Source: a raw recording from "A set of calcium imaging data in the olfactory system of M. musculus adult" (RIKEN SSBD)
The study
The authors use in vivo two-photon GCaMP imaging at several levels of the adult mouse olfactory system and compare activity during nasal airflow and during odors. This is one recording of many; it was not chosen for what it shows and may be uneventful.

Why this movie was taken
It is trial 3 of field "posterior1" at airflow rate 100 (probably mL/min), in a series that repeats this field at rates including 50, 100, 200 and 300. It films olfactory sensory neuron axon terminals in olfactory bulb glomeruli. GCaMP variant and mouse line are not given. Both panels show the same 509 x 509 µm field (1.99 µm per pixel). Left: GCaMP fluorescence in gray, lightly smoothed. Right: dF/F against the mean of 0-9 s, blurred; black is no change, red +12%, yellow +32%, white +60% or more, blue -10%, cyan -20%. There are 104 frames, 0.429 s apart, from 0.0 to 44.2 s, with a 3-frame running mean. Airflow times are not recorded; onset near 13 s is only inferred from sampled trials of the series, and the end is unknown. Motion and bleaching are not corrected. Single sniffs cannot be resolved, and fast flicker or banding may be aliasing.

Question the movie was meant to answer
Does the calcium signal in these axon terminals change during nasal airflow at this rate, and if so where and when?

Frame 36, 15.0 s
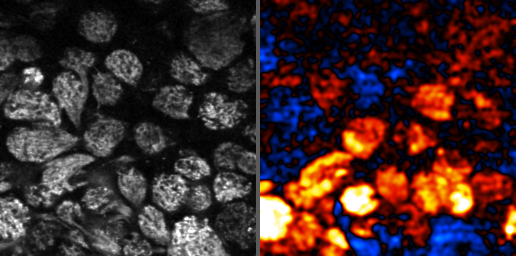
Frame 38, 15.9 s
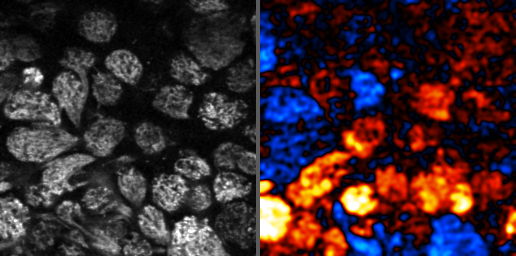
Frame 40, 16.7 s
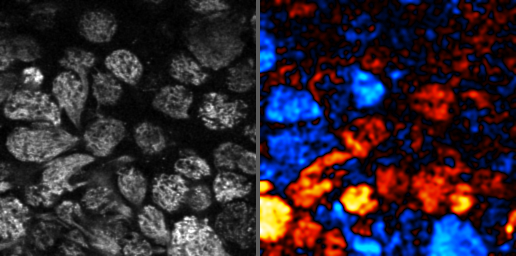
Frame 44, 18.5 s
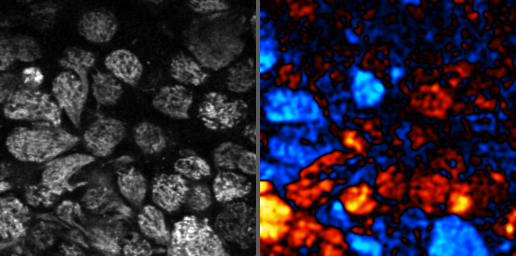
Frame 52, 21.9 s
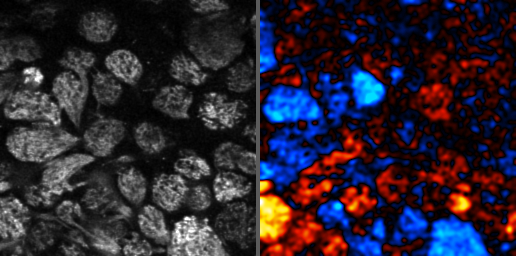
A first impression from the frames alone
Selective, slow loss of terminal signal below rest during the response, with a recovery that differs between glomeruli. Seen: several glomeruli fall below their 0-9 s mean from about 15 s, after the responders have begun to rise, and fill much of their outlines. The three measured in the notes reach about -12 to -15%. They hold near that level and begin recovering only after the responders fall near 24 s. The small upper-half one is back by about 37 s and the brightest and broad left-edge ones by about 44 s. Recovery far outlasts the fall, and nearby glomeruli rise at the same time. Known: olfactory sensory neurons can fire tonically, and their terminals receive GABA-B and D2 inhibition. Inference: this may be airflow-evoked suppression of resting input in particular receptor populations, or breathing-locked firing that slackens under imposed flow. A change in imaging depth is the main rival, because motion is uncorrected.

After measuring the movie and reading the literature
Air through the nose dims some smell inputs
While air is thought to be flowing through a mouse's nose, a few particular clusters of smell-nerve endings get dimmer as others get brighter; three of 37 outlined clusters or pieces dimmed in all six recordings checked, and they stayed dim at the gentlest flow even after the bright ones had faded.

Smell-sensing neurons can be active at rest, so an imposed stimulus could remove input as well as add it. The first reader saw several glomeruli dim during the presumed airflow, and they do. What causes it is untested: the data hold no reference label, depth stack, breathing trace or no-airflow trial.

In the main movie the small upper glomerulus loses about 30% of its displayed fluorescence, the broad left one 19%, the brightest lower one 13% and the large left one 8%; sham windows stay within about 3%. Eight of 37 segments fall by more than 8%, against none in sham windows. Percentages depend on the display's black level.

The dips belong to particular glomeruli. Three of 37 segments fall in all six movies at rates 50 to 300, two more in five, and 25 never fall. The reader's fourth glomerulus passes threshold in four. Trial 1 at rate 100 is weaker, on an unstable baseline. Dips begin near the responders' rise and most recovery follows their fall at about 24.5 s, although some dips relax earlier.

A depth shift is unlikely but not excluded. In-plane movement is at most 0.15 pixel, and the dip stops at the outline of the small glomerulus. Texture is mostly as well kept as in steady glomeruli, slightly worse in two regions at rate 300. Among seven fallers, baseline differences between movies resemble the dips in four of five comparisons, through depth or drifting resting activity.

The lowest rate is the informative case. At rate 50 the field's excitation has gone by about 21 s, yet the small, brightest and broad left glomeruli remain 24, 14 and 19% down until about the end of the flow. Inhibition that follows the imaged neighbours moment by moment does not explain that. But the onset burst at rate 50 is as large as at 100, so long-lasting inhibition is open. The large left and left-edge glomeruli roughly double their dips at higher rates, and two occasional fallers rise at rate 300. There is no single rule. The simplest account, an inference, is that flow lowers tonic, ambient-odour or breathing-driven input in a few receptor populations.

The nearest paper opened, PMC13116878, shows that resting glomerular activity depends on airflow and can fall; PMC7335155 reports odour-evoked inhibitory responses in glomeruli. What remains new is a time-locked fall in sensory terminals during imposed flow, in one field of one animal. The probable source, Iwata et al. 2017, could not be opened and may already show it.

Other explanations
1. Presynaptic GABA-B/D2 inhibition from neighbours or centrifugal input (about 20%). For: known pathway; top-left goes from -16% at 50 to -37% at 300 and LL from -8 to -19%; within-movie r in LL and top-left is positive in some 50 and 100 trials (0.14 to 0.53). Against: three dips outlast excitation at rate 50; the small one is shallower at 300 (-18%) than at 50 (-24%). PMC7335155 calls GABA-B reduction largely intraglomerular. A version proportional to excitation at each moment is contradicted for these three glomeruli only; a long-lasting version is open.
2. Depth change or motion (about 7%). Against: in-plane shift at most 0.15 pixel in the main movie; sharp outlines; neighbours steady. Not clean: texture correlation in dips (0.962-0.990) overlaps that of steady glomeruli (0.964-0.969) in the main movie, but at rate 300 the small and LL ones are slightly worse (0.962, 0.953 against 0.965, 0.969); baseline differences between movies correlate with the dips among 7 fallers at r 0.56-0.73 in four of five comparisons, -0.23 in the fifth (all segments: -0.04 to 0.34). The latter may be depth or drifting resting activity.
3. Blood volume, pH or other calcium-independent dimming (about 8%). Against: confined to some whole glomeruli. No reference label, so untested.
4. Bleaching, drift, scaling (under 5% as cause): onset is time-locked and signal recovers; drift does affect apparent recovery (50_4 and 300_2 end 5-12% low in several regions).
Slackened breathing-locked firing and ambient-odour washout are versions of the best explanation and cannot be separated here.
Could processing have made it? No projection is involved (one plane). The 3-frame mean blurs onset by about 0.4 s and blur softens borders, but neither makes a dip of many seconds. Black-level offset and gamma can change percentages, not sign. The dip is in the gray panel too, so it is not made by the dF/F display.

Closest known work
Nearest opened: PMC13116878 (passages read). Awake mice; basal glomerular activity partly driven by OSN firing and airflow; nostril plugging lowers it; some glomeruli slightly rise or fall during air/odour manipulations. Same: resting glomerular calcium depends on airflow and can go down. Differs: mixed pre- and postsynaptic label, minutes-long manipulations, little group effect of clean air. Left as new: a time-locked, repeatable fall in OSN terminals of a few glomeruli during imposed flow, outlasting neighbours' excitation at the lowest rate.
PMC7335155 (passages read): odour responses in OSN terminals, with 'inhibitory responses more easily detected in glomeruli than in OSN cell bodies'. Same: OSN terminals can fall. Differs: odour-evoked. It cites Inagaki et al. 2020 (widespread inhibition in OSNs in vivo), not retrievable, not read.
PMC3027679 (passages read): deodorised airflow in rats; 12 of 45 mitral cells air-sensitive, mostly gaining activity. Differs: output cells.
PMC6597857 (passages read): clean-air inhalation suppresses some tufted cells. Differs: postsynaptic.
PMC7378796 (passages read): OSN input locked to sniffing; no imposed-flow suppression in the passages read.

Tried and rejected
Inhibition that follows neighbours' excitation moment by moment: contradicted for three glomeruli; not for LL and the left edge.
Depth or motion: not supported by registration, outline and most texture values; faller-only baseline correlation and rate-300 texture leave doubt.
'Near-maximal at the lowest flow' as a rule for all fallers: rejected, LL and the left edge roughly double.
Onset lag as a secondary process: rejected, fits too loose.
Recovery time constants as receptor properties: rejected, many fits hit bounds and drift is uncorrected.
Brighter-at-rest glomeruli dip more: not supported (r=0.37 in the opposite direction, n=7).
Glomerulus near x26/y48 falls in 100_1 and rises late in most other trials: unstable, set aside.

